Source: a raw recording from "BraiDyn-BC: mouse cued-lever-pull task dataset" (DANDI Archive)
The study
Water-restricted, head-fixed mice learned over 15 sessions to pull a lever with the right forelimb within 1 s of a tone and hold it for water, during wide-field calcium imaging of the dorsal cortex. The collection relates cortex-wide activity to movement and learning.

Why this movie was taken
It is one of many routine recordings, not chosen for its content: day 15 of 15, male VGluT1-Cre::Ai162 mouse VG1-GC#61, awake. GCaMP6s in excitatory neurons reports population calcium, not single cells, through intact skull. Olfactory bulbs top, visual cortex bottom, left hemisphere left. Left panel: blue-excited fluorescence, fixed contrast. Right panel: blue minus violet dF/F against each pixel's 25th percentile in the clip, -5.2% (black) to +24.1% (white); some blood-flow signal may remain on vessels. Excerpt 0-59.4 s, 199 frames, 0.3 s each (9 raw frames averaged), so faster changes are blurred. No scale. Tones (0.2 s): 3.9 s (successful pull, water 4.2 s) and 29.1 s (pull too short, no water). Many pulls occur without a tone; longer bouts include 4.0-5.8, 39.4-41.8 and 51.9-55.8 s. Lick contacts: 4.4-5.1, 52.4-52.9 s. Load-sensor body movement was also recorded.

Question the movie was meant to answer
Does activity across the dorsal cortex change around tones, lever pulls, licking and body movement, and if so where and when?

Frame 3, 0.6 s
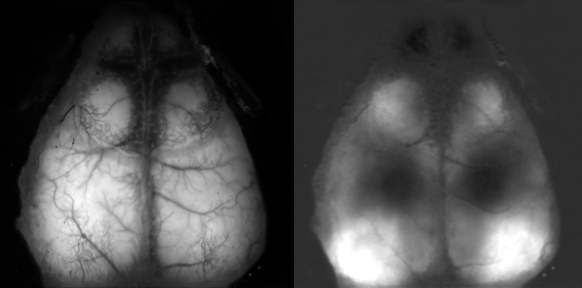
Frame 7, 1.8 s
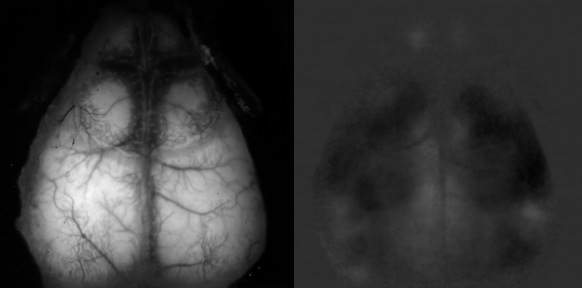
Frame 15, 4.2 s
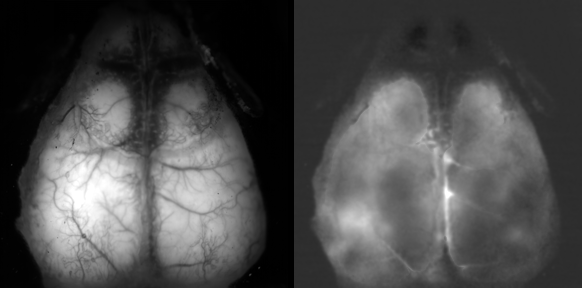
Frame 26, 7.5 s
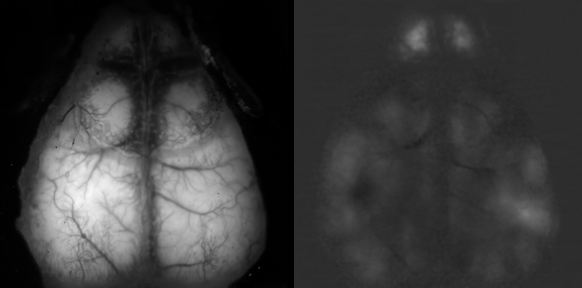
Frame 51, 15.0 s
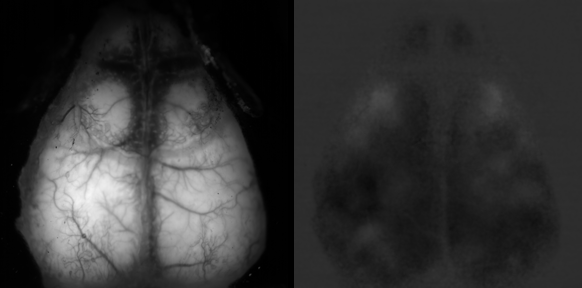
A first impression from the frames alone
Large, brief visual-frontal bursts in quiet periods: a natural state event or interictal-like activity. Seen in frames: visual cortex reaches the top of the scale within one 0.3 s sample at 0.6 s, nearly symmetrically and with a spared central core; 20.1 s has a similar layout. From the notes: the first burst falls from over 20% to 3% by 1.2 s, and another at 27.6 s occurs in near stillness. Established knowledge: some transgenic lines expressing GCaMP6 broadly in excitatory neurons show large, brief, epileptiform-like cortical events. Whether this line or animal does is unknown, and the notes did not consider it. Inference: the bursts may be spontaneous network or arousal events, responses to eye or whisker movement, or aberrant synchrony. The fall is also steep for GCaMP6s, so blood-flow correction may sharpen it.

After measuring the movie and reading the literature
Brief two-sided visual cortex bursts in resting mice
In two of four mice, both sides of the visual cortex lit up for under a second, sometimes with the frontal cortex, and in 31 of 33 such bursts the limb area was unusually quiet just beforehand, but no electrical, eye or face recordings were available to show whether the cause is natural or abnormal.

What decides between a natural and an abnormal origin, field potentials with eye and face video, could not be examined, so the cause stays untested.

The bursts are real. At 0.6 s both visual regions rise from about -1% to 22% within one frame and have halved one frame later; similar peaks come at 15.9, 20.1, 25.5, 27.6 and 36.0 s. They are present in uncorrected fluorescence, the surround is flat and the image does not shift, so correction, light or motion did not make them. Averaging nine frames does shape them: an ideal impulse would already look 0.56-0.84 s wide, so true duration is unknown. Baselines and z-scores come from one-minute excerpts.

The first description needs narrowing. Frontal cortex joins in 2 of 6 events here and 20 of 33 overall. Three of six here overlap movement and load is not low. Limb cortex is not always spared: it rises at 15.9, 36.0 and 52.2 s.

Narrow visual events occur in 2 of 4 mice: 19 in mouse #61 over three sessions, 14 in #129, none in #105 or #130, which had two frontolateral events instead. Limb cortex is below its mean 0.6 s before 31 of 33, significantly in each of the four movies, in uncorrected signal and across thresholds; broad visual peaks lack this (8 of 19). That is the firmest result.

Several measurements limit it. Narrow frontal events share the limb low (10 of 11). Only 16 of 38 limb-low runs contain or precede a burst, near chance in most movies. The bulb low (25 of 33) holds alone only in this clip and also precedes broad peaks. Load is low in the other three movies, but movement overlap falls below chance in only one of four.

I infer, at about even odds, synchronised bursts of a low-activity state. Interictal-like activity remains possible: size and rate overlap published events and a two-group width fit is preferred, though the width floor makes that fit uninformative. Against it, published events favour anterolateral cortex and are stereotyped, whereas these are posterior and variable, and the authors report no aberrant events, in a figure I could not see. Eye or face movement is equally untested.

The nearest paper opened is PMC5604087; slow-wave motifs linking visual and motor cortex are also known. What is left as new is the preceding limb low in two mice, a modest addition. Full-rate data and the dataset's eye video could test it.

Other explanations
(a) Aberrant, interictal-like events, about 20%, untested without field potentials. For: >10% dF/F, 0.07-0.24 Hz, two-sided, onset within one frame; two-group width-amplitude fit preferred (BIC 203 vs 213). But an ideal impulse with 0.56 s decay and 0.3 s averaging already measures 0.56-0.84 s wide, so this test cannot decide. Against: published events favour anterolateral cortex, are usually weak or absent in visual cortex and are stereotyped; here map correlation ranges from 0.18 to 0.92 in this clip and to -0.49 in #129; the authors report none. The frontolateral events in #130 and the 19.5-22.5 s frontal train look nearer the published layout.
(b) Eye opening, blink, saccade or whisking, about 25%, untested: videos exist but were not available. For: visual focus; two events at pull onset. Against: frontal recruitment in 20 of 33, preceding limb low, eyes shielded.
(c) Motion, blood flow, clipping or display as the cause, <5%.

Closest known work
Nearest: PMC5604087 (opened), aberrant large brief events in GCaMP6 lines. Same: >10% dF/F, >0.1 Hz, two-sided, brief. Differs: mainly Emx1/Ai93, anterolateral, usually absent in visual cortex; Ai162 not in the passages read; Slc17a7-Cre;Ai95 0/7. What is left as new: posterior, variable bursts in VGluT1-Cre::Ai162 with a limb-cortex low beforehand.
PMC5401891 (opened): slow-wave motifs, visual-to-motor ones increasing toward awakening. Differs: voltage imaging, anaesthesia to sedation.
PMC6510533 (opened): large bilateral ongoing fluctuations in task mice. Differs: strongest near the midline, less bilateral in monocular V1.
PMC10089924 (opened): bi-hemispheric synchrony rises as arousal falls. Differs: local field potential and astrocytes in visual cortex.
PMC12894671 (opened): spontaneous 5 Hz bouts in V1; 5 Hz cannot be resolved here.
PMC5550430 (opened): drug-induced V1 interictal events.
PMC5883328 (opened): area-dependent arousal effects, voltage.
PMC9653484 (not opened; abstract): occipital activation in REM sleep.

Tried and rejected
Correction artefact, light flash, motion or clipping as cause. A fixed visual-frontal network (20 of 33). Quiet-only occurrence in this clip. Olfactory-bulb low as a specific precursor: 1 of 4 movies passes alone, and broad peaks share it. Limb low as a predictor of bursts: 16 of 38 runs. Width-amplitude clustering as proof of interictal events: impulse width floor 0.56-0.84 s. Steinmetz-like stereotypy. Searches for Ai162-specific reports found none.

